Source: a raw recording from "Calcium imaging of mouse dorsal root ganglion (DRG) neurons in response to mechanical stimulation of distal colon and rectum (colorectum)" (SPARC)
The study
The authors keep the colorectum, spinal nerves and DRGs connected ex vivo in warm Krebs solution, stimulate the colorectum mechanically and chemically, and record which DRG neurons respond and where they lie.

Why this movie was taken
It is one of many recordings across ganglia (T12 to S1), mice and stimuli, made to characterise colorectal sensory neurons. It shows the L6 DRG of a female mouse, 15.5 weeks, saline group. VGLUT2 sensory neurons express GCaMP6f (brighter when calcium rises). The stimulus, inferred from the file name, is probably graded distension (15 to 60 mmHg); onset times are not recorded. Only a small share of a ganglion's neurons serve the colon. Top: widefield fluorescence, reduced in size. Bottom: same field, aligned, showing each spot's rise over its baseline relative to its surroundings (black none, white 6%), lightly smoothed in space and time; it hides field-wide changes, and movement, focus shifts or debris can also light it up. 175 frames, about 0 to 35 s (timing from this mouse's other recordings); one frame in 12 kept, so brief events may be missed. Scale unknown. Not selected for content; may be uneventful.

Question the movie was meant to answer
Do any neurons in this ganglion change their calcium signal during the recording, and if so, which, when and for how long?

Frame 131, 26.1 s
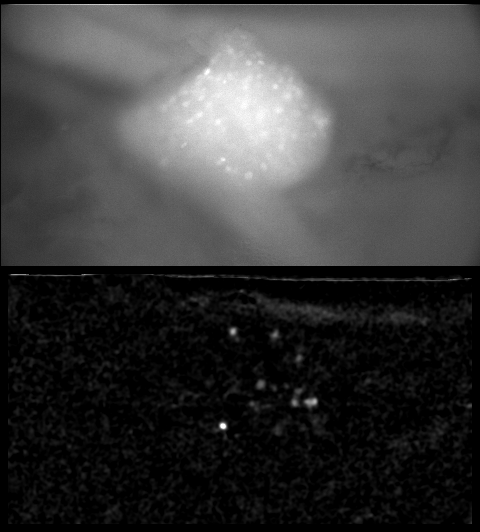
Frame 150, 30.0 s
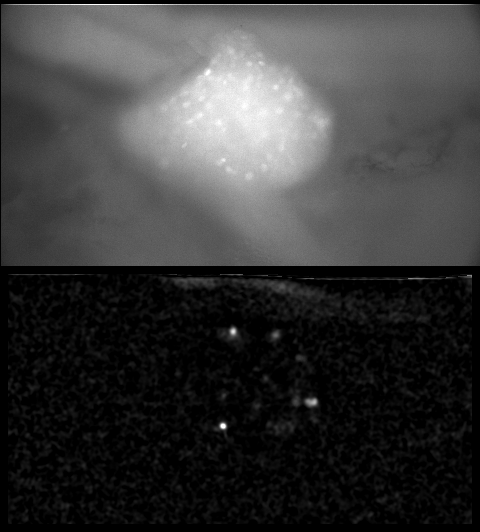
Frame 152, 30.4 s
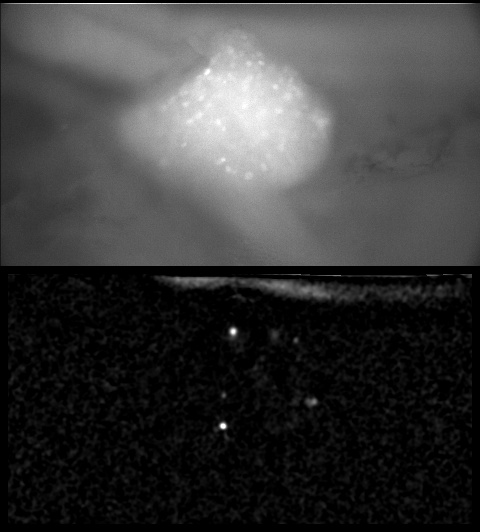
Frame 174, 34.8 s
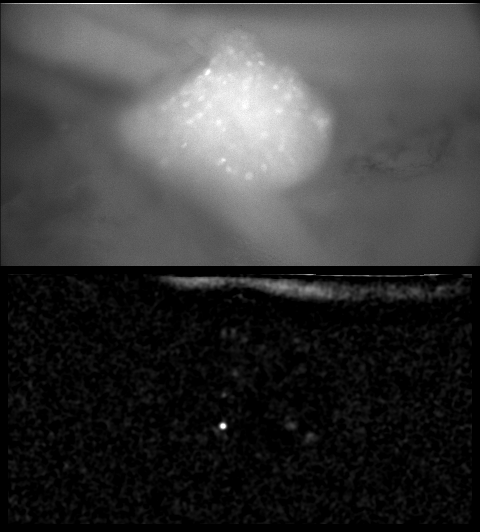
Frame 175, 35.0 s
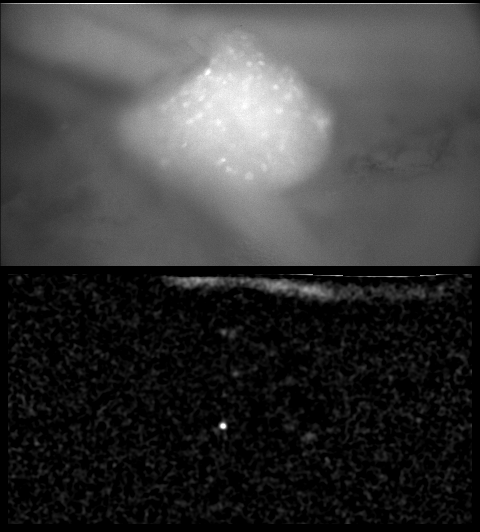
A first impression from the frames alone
The tip neuron brightens as stretch is released, then fires again about 3 s later with no stretch. Seen: while the ganglion slides back from about 29.8 s and the flank sites dim, the tip soma rises from about 6 to 7.6% by 30.4 s and decays. It jumps by nearly 3% at 32.8 s with almost no tissue movement. It showed no signal in the first 12 s, before its first recruitment. Known: afterdischarge and responses to unloading occur in some mechanosensory afferents, and one spike adds about 3% in these somata. Inference: strong or repeated distension leaves the ending briefly excitable, or the gut contracts by itself after the series and excites it. A late step without ganglion movement would be a useful sign of true firing.

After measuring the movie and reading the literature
Gut nerve cell fires once after distension ends
A sensory neuron in the mouse L6 ganglion that responds to stronger stretching of the gut gave one more small calcium pulse about 2.5 seconds after the last stretch ended, and the same cell clearly did so in one of two other recordings; why it did so is untested.

What cannot be tested comes first. There is no gut pressure, no wall-motion record, no muscle block, and 11 of 12 raw frames are missing, so the cause and the spike-like shape of the late pulse are untested. The claim is about one soma in one mouse.

Seen: a neuron near the tip of this L6 ganglion is silent before stimulation and through the first distension, the largest movement of the movie, then irregularly active through steps 2-4. It behaves likewise in both other distension movies of this mouse and has no events in both shear movies. By the source paper's four 5-s steps of 15, 30, 45 and 60 mmHg this suggests a high-threshold muscular afferent; pressures are inferred.

The rise around the fourth release is real (2.1 to 4.8%) but is not a convincing unloading response. It starts before the fastest movement, similar jumps recur through steps 2-4, and only 1 of 9 effective releases shows it. The quoted 6 to 7.6% cannot be read from a panel clipped at 6%.

The pulse at 32.8 s is solid as a signal. After a decay to 0.9% the soma rises to 2.25% in one frame and 3.0% by 33.2 s. It is the strongest change in the ganglion then (8.4 robust SD; next 4.2) and has the soma's shape. Alignment and smoothing did not create it: it is in the unregistered, unsmoothed top panel (1.40 to 3.57%). Keeping one frame in 12 could hide its onset but not invent a rise that lasts over a second.

It repeats clearly in 1 of 2 other distension movies (lyr2_1, 33.6 s); the lyr1_2 step (0.83) is no larger than that movie's quiet maximum (0.84). Over three movies the late rate exceeds the cell's quiet rate (2 in 7.7 s against 0 in 100.6 s, p = 0.005, threshold and window post hoc) but equals its rate during the steps (p = 1.0). None of 7 other distension-responsive cells does this.

Evidence on cause is split. Tissue creeps back towards its distended position with both clear pulses, which favours a small contraction. Against that, no other stretch-responsive cell of the 7 fires, the jump may lead the movement here, and a later movement in lyr1_2 brings no pulse. After-discharge is nearly as likely. Muscular afferents are known to respond to contraction (PMC6288476). Neither the record nor the parts of the paper read or searched discuss post-distension firing. What is new is only the timing in one cell.

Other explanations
1. Intrinsic after-discharge following noxious distension (about 38%). For: 2 of 3 distension movies, quiet otherwise, only this cell. Against: signal was near baseline before the jump; not separable from contraction without pressure.
2. Chance spontaneous firing (about 15%). For: one event per movie, only 2 events, chosen after inspection. Against: 0 events in 100.6 s of quiet time at threshold 0.9 (1 at 0.8).
3. Movement, focus or neighbour contamination (about 7%). For: slight tissue creep coincides. Against: step-1 movements, much larger, change this soma by at most 0.4%; soma-shaped single spot; sharpness flat; present in unregistered pixels.
4. True unloading response, 30 s event only (about 15%). Against: 1 of 9 releases.
5. GCaMP decay alone: rejected for 32.8 s; points lie about 0.9-2.2% above the fitted decay.

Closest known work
Nearest: PMC6288476 (opened by keyword), review: muscular afferents are activated by contraction as well as distension. Same: class and organ. Differs: no post-distension timing. What is left as new is only the timing of one late pulse in one cell.
PMC7991386 (opened): same rig, stimulus and class; nothing found on activity after the last step.
PMC6513768 (opened by keyword): same preparation, 791 afferents; transients follow single spikes up to 4 Hz; no match for release, after-discharge, spontaneous or contraction.
PMC3791392 (opened by keyword): stretch-evoked transients in mouse rectal endings with contraction blocked.
PMC5298880 (opened by keyword): irregular spontaneous firing in human rectal nerves, multi-unit.
PMC5835233, PMC13254814 (opened by keyword): nothing on after-discharge found.
After-discharge in visceral afferents is recalled as known; I opened no paper that tests it.

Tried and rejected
Motion artefact: rejected for 32.8 s (step-1 control, shape, sharpness, unregistered pixels). Systematic release response: rejected, 1 of 9. My earlier '3 of 3 movies' for the late pulse: withdrawn, the lyr1_2 step is within its quiet range. Late firing as a population effect: not found, 0 of 7 other distension-responsive cells. Co-activity of (296,74): 4.2 robust SD here and the strongest site in lyr2_1 at 33.6 s (11.9), but that cell also jumps in both shear movies, so it is weak evidence for contraction. Sites brightening after 30 s, (224,129) and (235,108), not consistent across movies, not pursued. Edge-shift estimate too coarse; panel edge strip used instead. S1 movie not usable for this soma.

